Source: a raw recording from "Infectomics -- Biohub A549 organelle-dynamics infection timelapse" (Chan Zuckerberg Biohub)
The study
Live A549 human lung adenocarcinoma cells carrying a fluorescent organelle reporter and a viral-infection sensor are imaged in 3D over time on Mantis, a combined label-free and light-sheet microscope, uninfected or infected with Zika or dengue virus.

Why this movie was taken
It is one field (well C4) of 12 filmed for dengue virus at MOI 5 with this marker; 12 uninfected fields serve as controls. It was not selected for what it shows. Top: fluorescence, green = SEC61B (endoplasmic reticulum), magenta = mCherry infection sensor. From general knowledge, not the record, such sensors are anchored in the ER and move to the nucleus once cut by the viral protease. Bottom: label-free phase of the same field, one plane. 50 frames, 26.6 min apart, from 3.5 to 25.24 h after infection (start time taken from the archive's 'hours post perturbation'); 0.182 µm per pixel. Frames 33 and 40 are empty (black). Fluorescence is a projection that may not span the whole cell depth, with gamma 0.7 and fixed contrast; bright parts can saturate. Bleaching, drift and focus are uncorrected. Fields of one well may overlap.

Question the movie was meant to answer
Do the ER marker, the sensor's distribution and the cells' form change during dengue infection, and if so when and in which cells?

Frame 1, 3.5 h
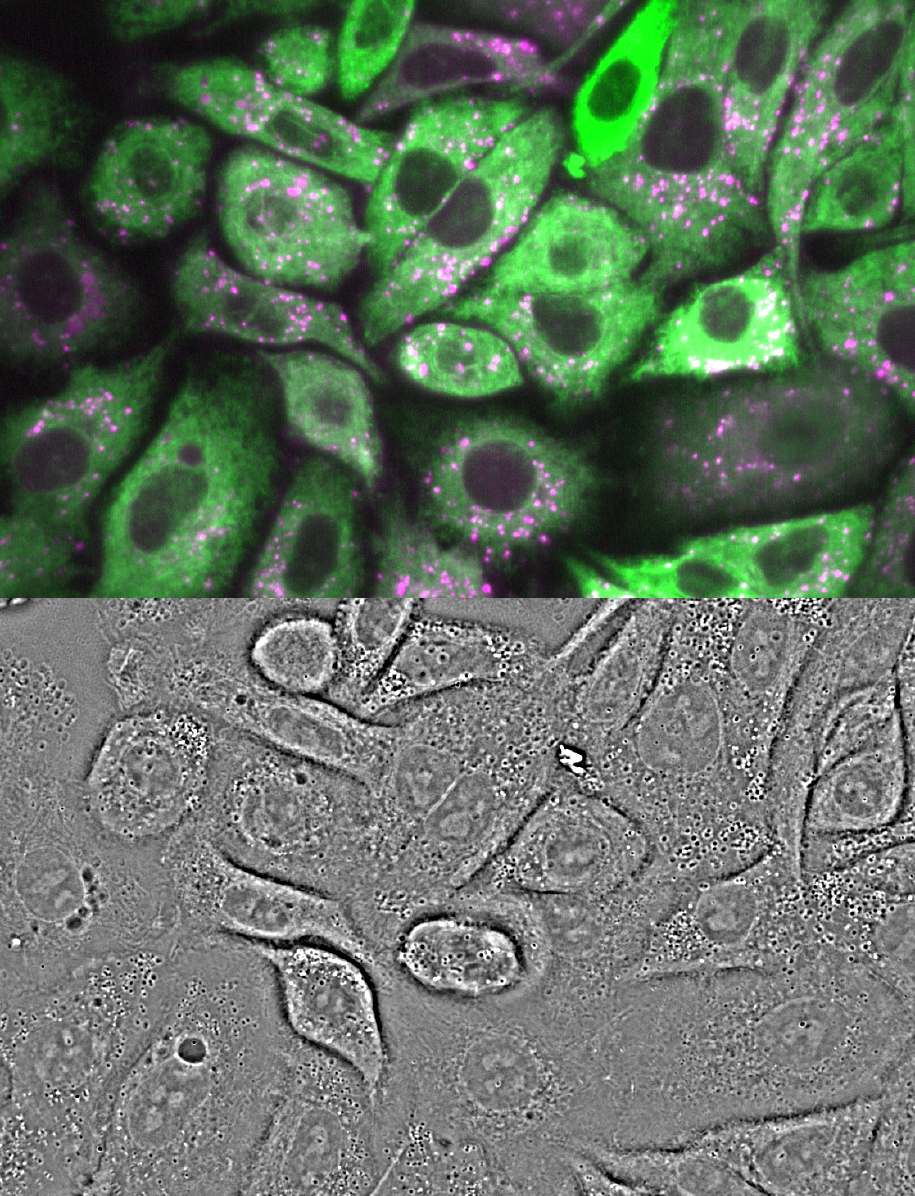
These A549 lung epithelial cells carry the organelle that dengue virus takes over. SEC61B is part of the translocon, the ER membrane channel through which new secretory and membrane proteins enter. Dengue enters by endocytosis, and its genome is translated at the ER into one polyprotein, cut partly by the viral protease NS2B-NS3; in other work, replication then remodels ER membranes into vesicle packets. The sensor should report that protease by releasing mCherry from the ER to the nucleus, so the experiment asks which cells cross that step, when, and whether ER and cell shape change with it.

At 3.5 h the cells look largely pre-response. SEC61B spreads through the cytoplasm, densest around nuclei and thinning toward the edges, and most nuclei stand out as dark, unfilled ovals. Its level differs severalfold between neighbours, probably from uneven reporter expression. The sensor is mostly in cytoplasmic puncta rather than a smooth ER pattern; these may be lysosomes holding acid-resistant mCherry, or aggregates. No nucleus shows clear mCherry accumulation; the faint haze in some is a baseline to compare against. Most cells are spread, with intact nuclei and nucleoli in phase. A few are compact or rounded, which at this hour need not mean infection.

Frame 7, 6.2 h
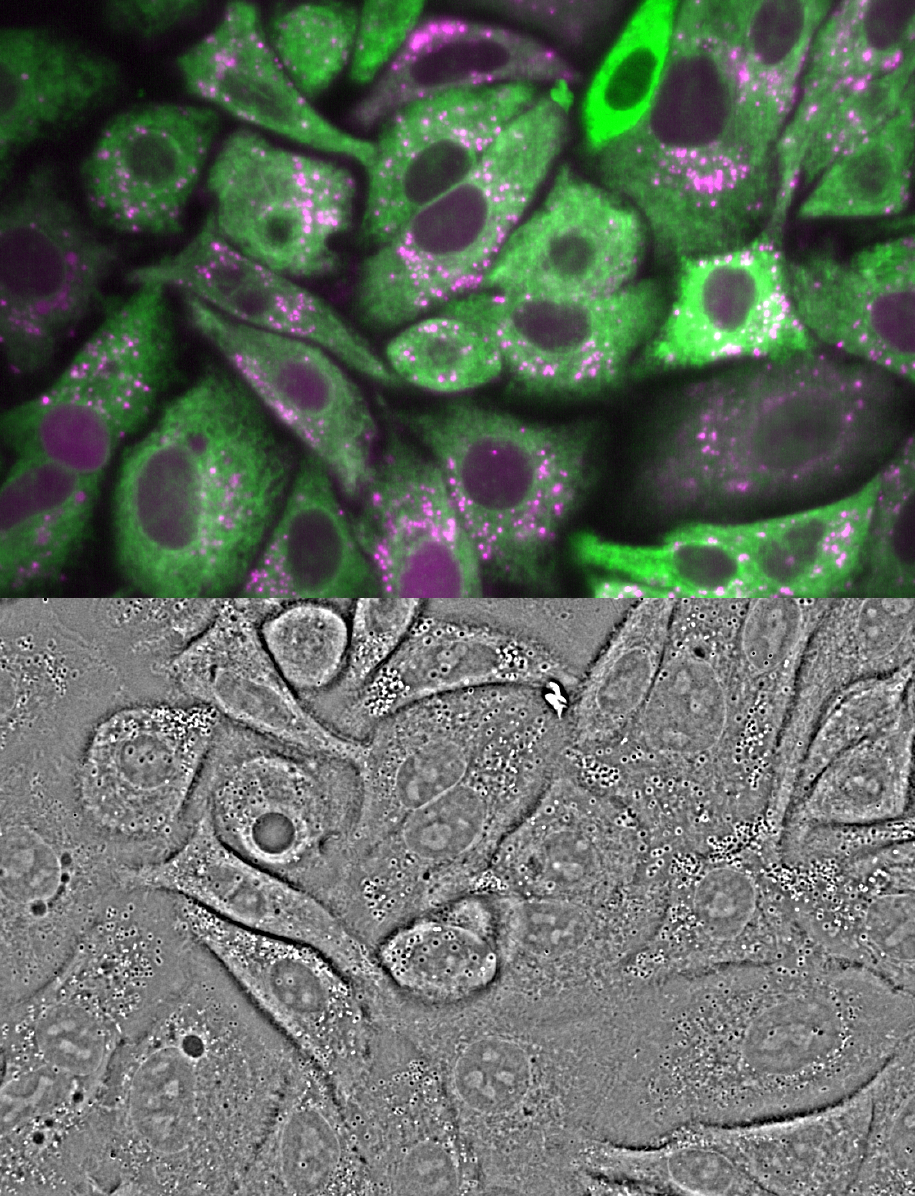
A first group of cells has probably crossed the protease step: mCherry now fills nuclei that were dark or only faintly hazy at 3.5 h. It builds gradually from about 5 h and is clearest in the two neighbours at lower left and a cell at the lower edge, and weaker in several others. Many nuclei stay dark, so timing differs between cells, perhaps with virus dose, translation or sensor level. The gain is modest and early for dengue, but uninfected cells with the same sensor keep dark nuclei at this hour, so slow background release is unlikely.

The ER has not visibly reorganised, and nucleoli remain clear in the positive nuclei, so any cleavage precedes gross damage. Puncta persist; in one large cell they gather beside the nucleus, as lysosomes moving inward would.

One cell whose nucleus shows no clear mCherry grows a smooth vacuole, steadily from 3.9 h, that excludes SEC61B; it is probably endocytic, with no clear tie to infection. A compact spindle cell elongates and spreads.

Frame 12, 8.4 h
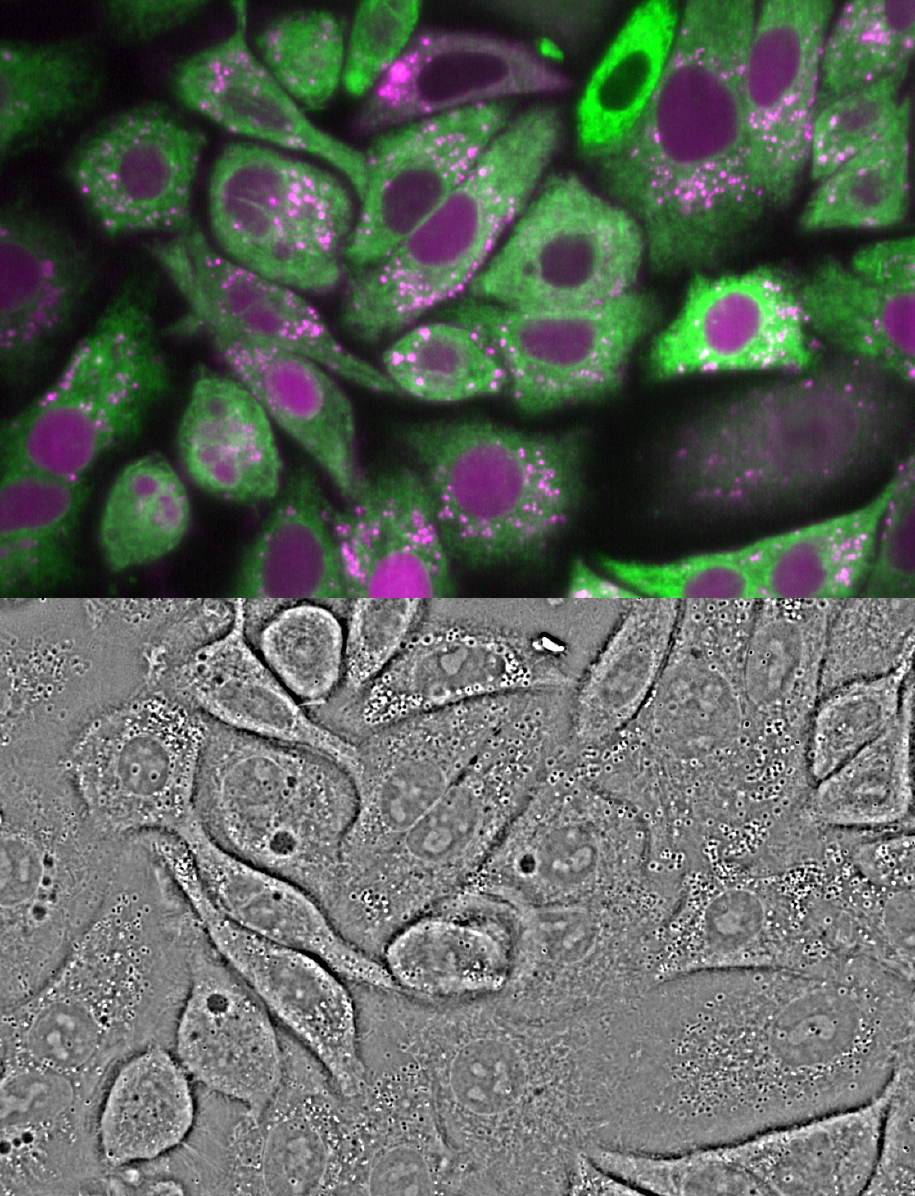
Release of mCherry is spreading through the population, as expected if viral protease is accumulating, though unevenly. The strongly SEC61B-expressing cell right of centre goes from a hazy nucleus to a clearly filled one, its nuclear mCherry roughly doubling since 6.2 h, and the spindle cell and lower-centre cell rise too. Of the two tightly apposed central cells, one gains about twice as much as its neighbour, so timing is set cell by cell. The brightest ER cell at the top keeps a dark nucleus, but it carries almost no mCherry anywhere, so it cannot report on protease either way. Many nuclei rise modestly together, as a shared dose of virus would produce; uninfected nuclei show no such rise, which argues against background release. The ER still shows no obvious remodelling.

The large lower-left cell rounds up by 7.9 h and has divided by 8.4 h. Its daughters already hold mCherry in lobed patches, probably re-forming nuclei importing freed sensor, so any early infection here has not blocked mitosis.

The large vacuole collapses abruptly between 7.5 and 7.9 h, leaving a small remnant while its cell stays intact; fusion with the plasma membrane or rapid fluid loss could explain this.

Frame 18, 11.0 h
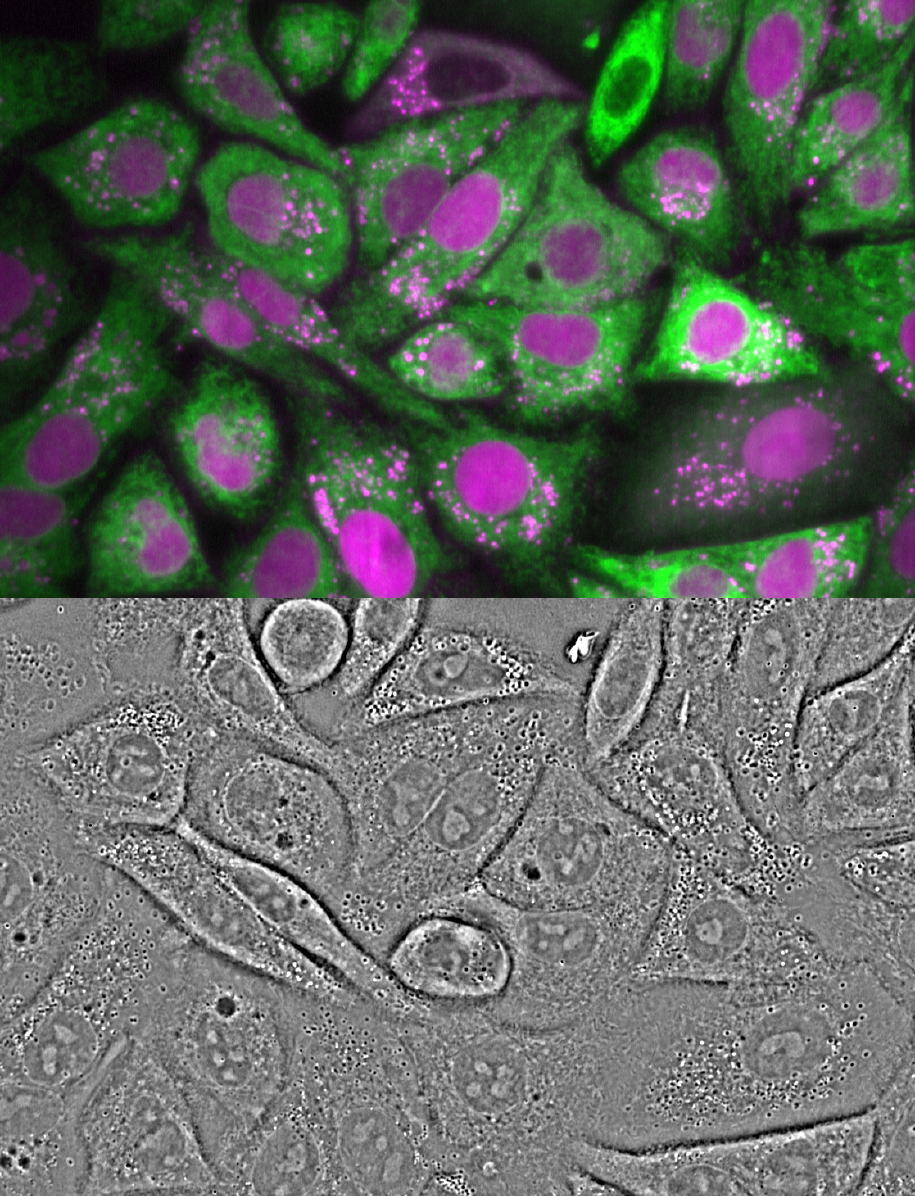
Nuclear mCherry keeps building, so sensor cleavage, probably by accumulating viral protease, is continuing in cells already responding and spreading to weaker ones. The rise is gradual: the large, SEC61B-poor cell at right goes from haze to a clearly filled nucleus, and the right-hand of the two apposed central cells pulls further ahead of its partner. The top-centre spindle cell is informative: it holds diffuse cytoplasmic sensor yet its nucleus stays dark, so release is not automatic wherever sensor is made. Either it is uninfected or its protease is late. Nuclei in uninfected fields are just as dark at this hour, several-fold below the responders here, so release depends on infection rather than on time in culture.

The large-nucleated cell at upper right retracts by 9.7 h and has divided by 10.2 h. Its nuclear mCherry disperses, then refills both daughter nuclei by 10.6 h, consistent with import of freed sensor. The earlier lower-left daughters have flattened and spread. Cells with released sensor therefore still complete mitosis, and SEC61B shows no clear ER remodelling.

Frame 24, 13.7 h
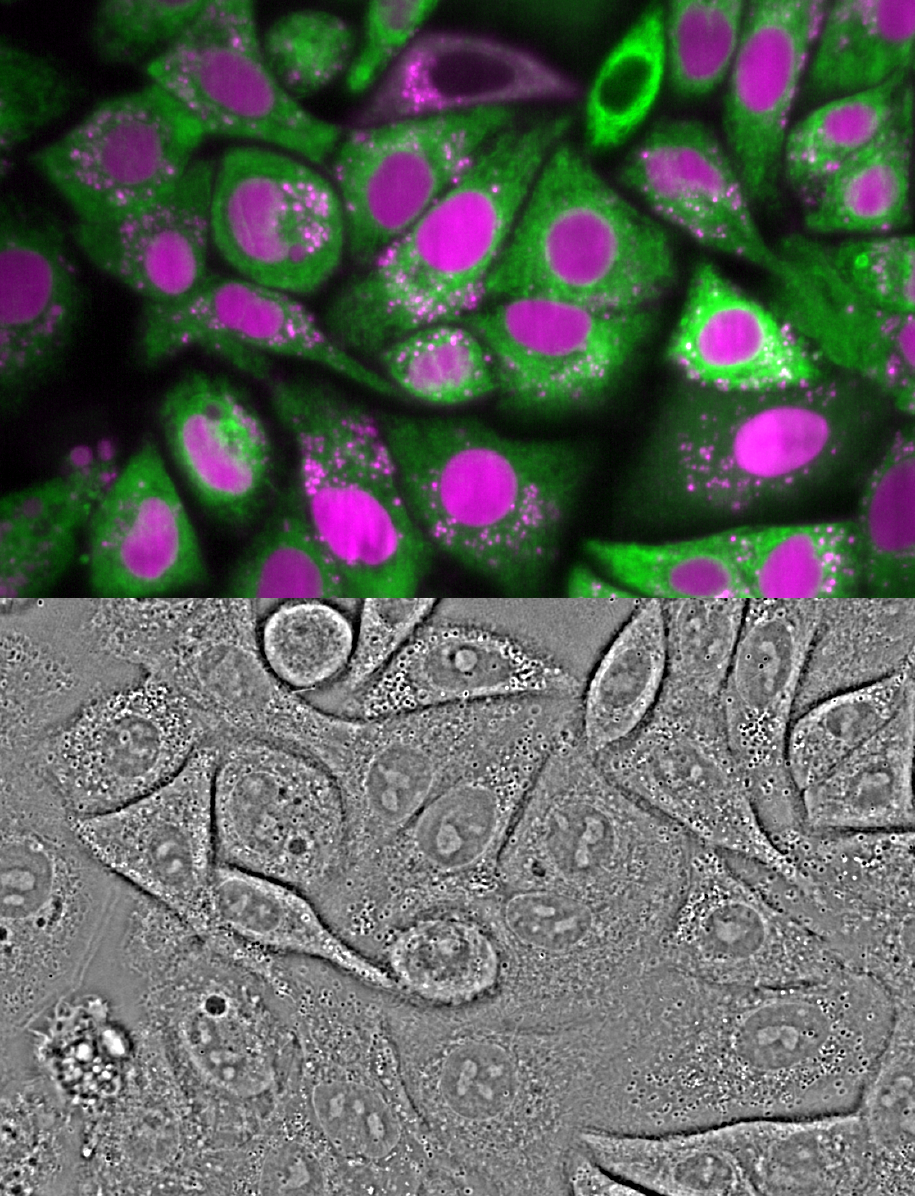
The first probable death occurs among the responding cells. Between 11.9 and 12.4 h, the mCherry-filled nuclei at the lower-left edge vanish, and a shrunken, heavily blebbed body appears there in phase, with mCherry later in a few rounded fragments. This looks like apoptosis of at least one cell; the other may have died or moved away. These were among the earliest to release sensor, and no comparable collapse has occurred by this hour in uninfected fields, so virus-induced death is plausible, though this is a single event.

Elsewhere release continues without collapse. The lagging partner of the two central cells, the triangular cell beside them and the SEC61B-poor cell at right all gain nuclear mCherry, probably through continuing cleavage and import. The top-centre spindle cell, with plentiful sensor, still has a dark nucleus, as uninfected cells do, so it may have escaped infection or hold it in check.

One of the paired spindle cells at left separates and spreads, so motility persists. In the vacuolated lower-left cell, SEC61B concentrates beside the nucleus, perhaps from compaction of the cell rather than viral ER remodelling.

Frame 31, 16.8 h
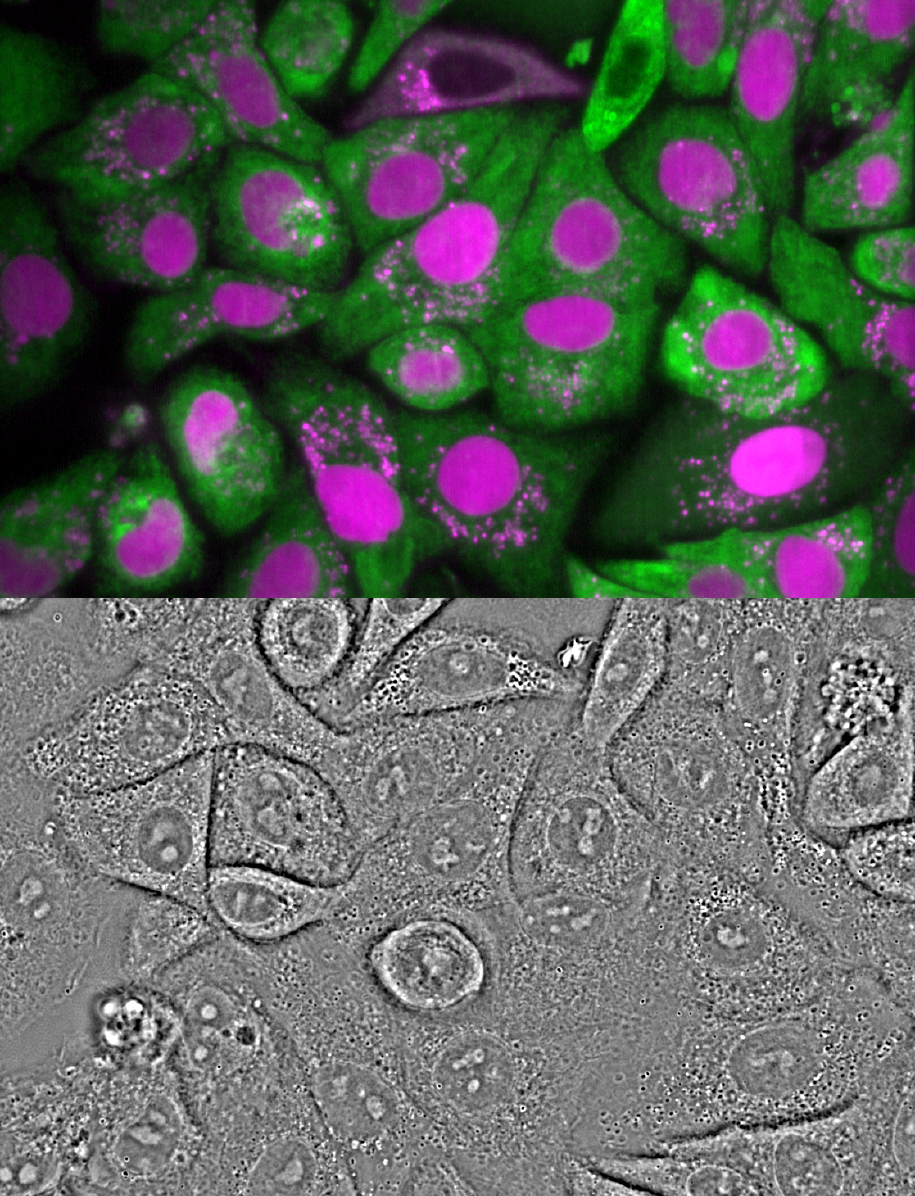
A second responding cell now probably dies by apoptosis. One of the compact pair at upper right, two cells that have been pressed together since 3.5 h, is intact at 16.4 h but a heavily blebbed body at 16.8 h, its filled nucleus no longer visible. Its neighbour keeps an intact mCherry-filled nucleus, so death, like release, is decided cell by cell. The two daughters of the 10.2 h division, lying beside this pair, also keep intact filled nuclei. Viral stress is plausible, since uninfected fields show no such collapse by this hour.

Blebbing alone is not commitment to death: the compact central cell blebs from 14.1 to 15.9 h, then is smooth and round by 16.4 h with nuclear mCherry retained, suggesting reversible cortical contraction.

Nuclear mCherry has largely levelled off, as if import, sensor supply and turnover are near balance. The top-centre spindle cell stays dark-nucleated.

SEC61B gathers against the nucleus in three left-hand cells: both daughters of the 8.4 h division and the cell that held the large vacuole. In the vacuolated daughter the patch has dispersed by 16.8 h; the other two keep theirs. Early viral ER reorganisation is possible, but uninfected cells with indented nuclei carry similar patches, so organelle crowding explains them as well.

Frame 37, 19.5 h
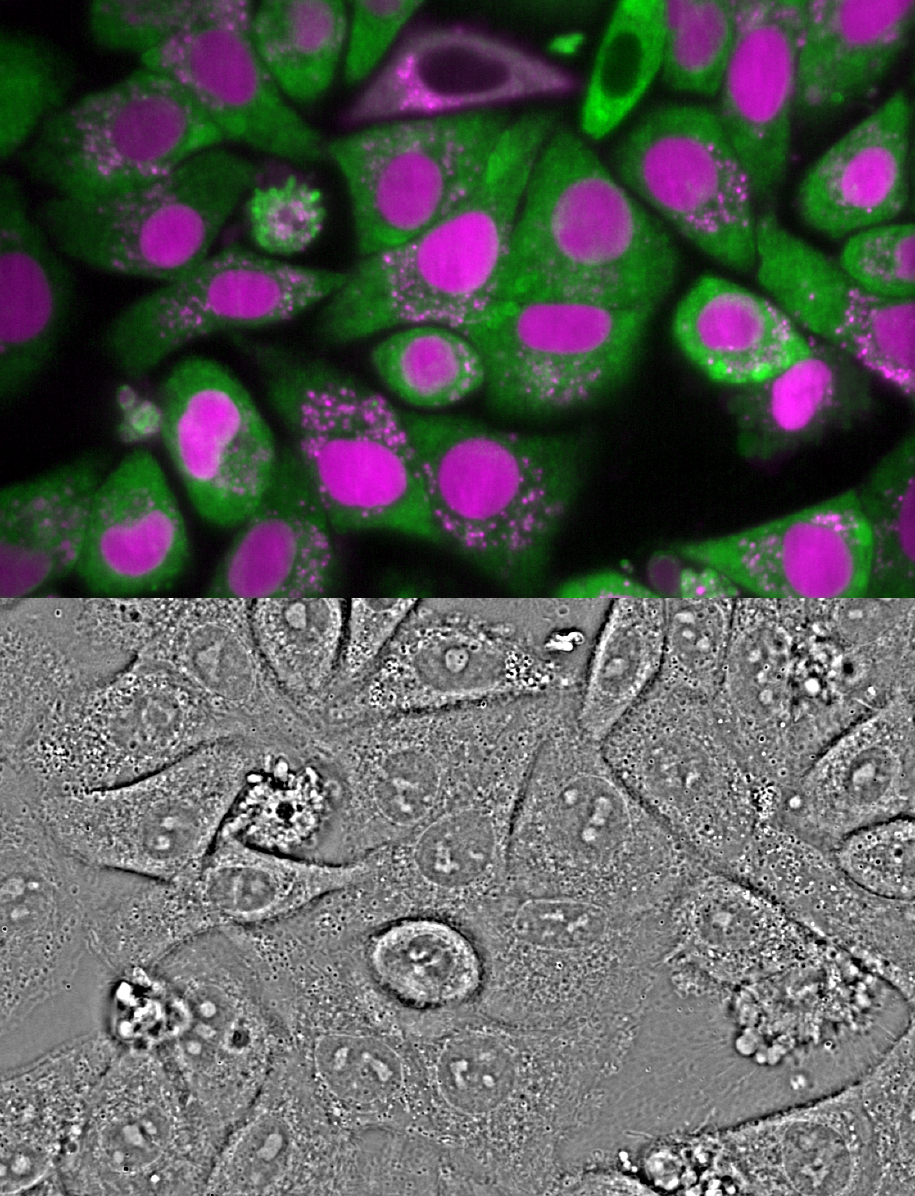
Death is accelerating among cells that have released sensor: three more probably enter apoptosis, against two events in all the hours before. A lower-edge cell is blebbed by 18.1 h, one of the left-hand cells with a perinuclear SEC61B patch by 18.6 h, and the SEC61B-poor cell at right, long one of the strongest responders, between 19.0 and 19.5 h. This last cell collapses away from its spread area but still holds mCherry in a shrunken nucleus, so its nuclear barrier has probably not yet failed; in the left-hand cell the filled nucleus is no longer visible and the ER is broken into clumps.

All three had mCherry-filled nuclei, while the dark-nucleated top-centre spindle cell survives. That fits virus-induced death, as does the absence of such collapses in uninfected fields, though other strong responders remain intact.

The lower-left daughter's SEC61B patch has largely dispersed by 18.1 h without death, which argues against stable viral ER remodelling there. The compact central cell blebs again from 18.1 to 19.0 h and again keeps its filled nucleus, so its cortex contracts repeatedly without committing the cell to death.

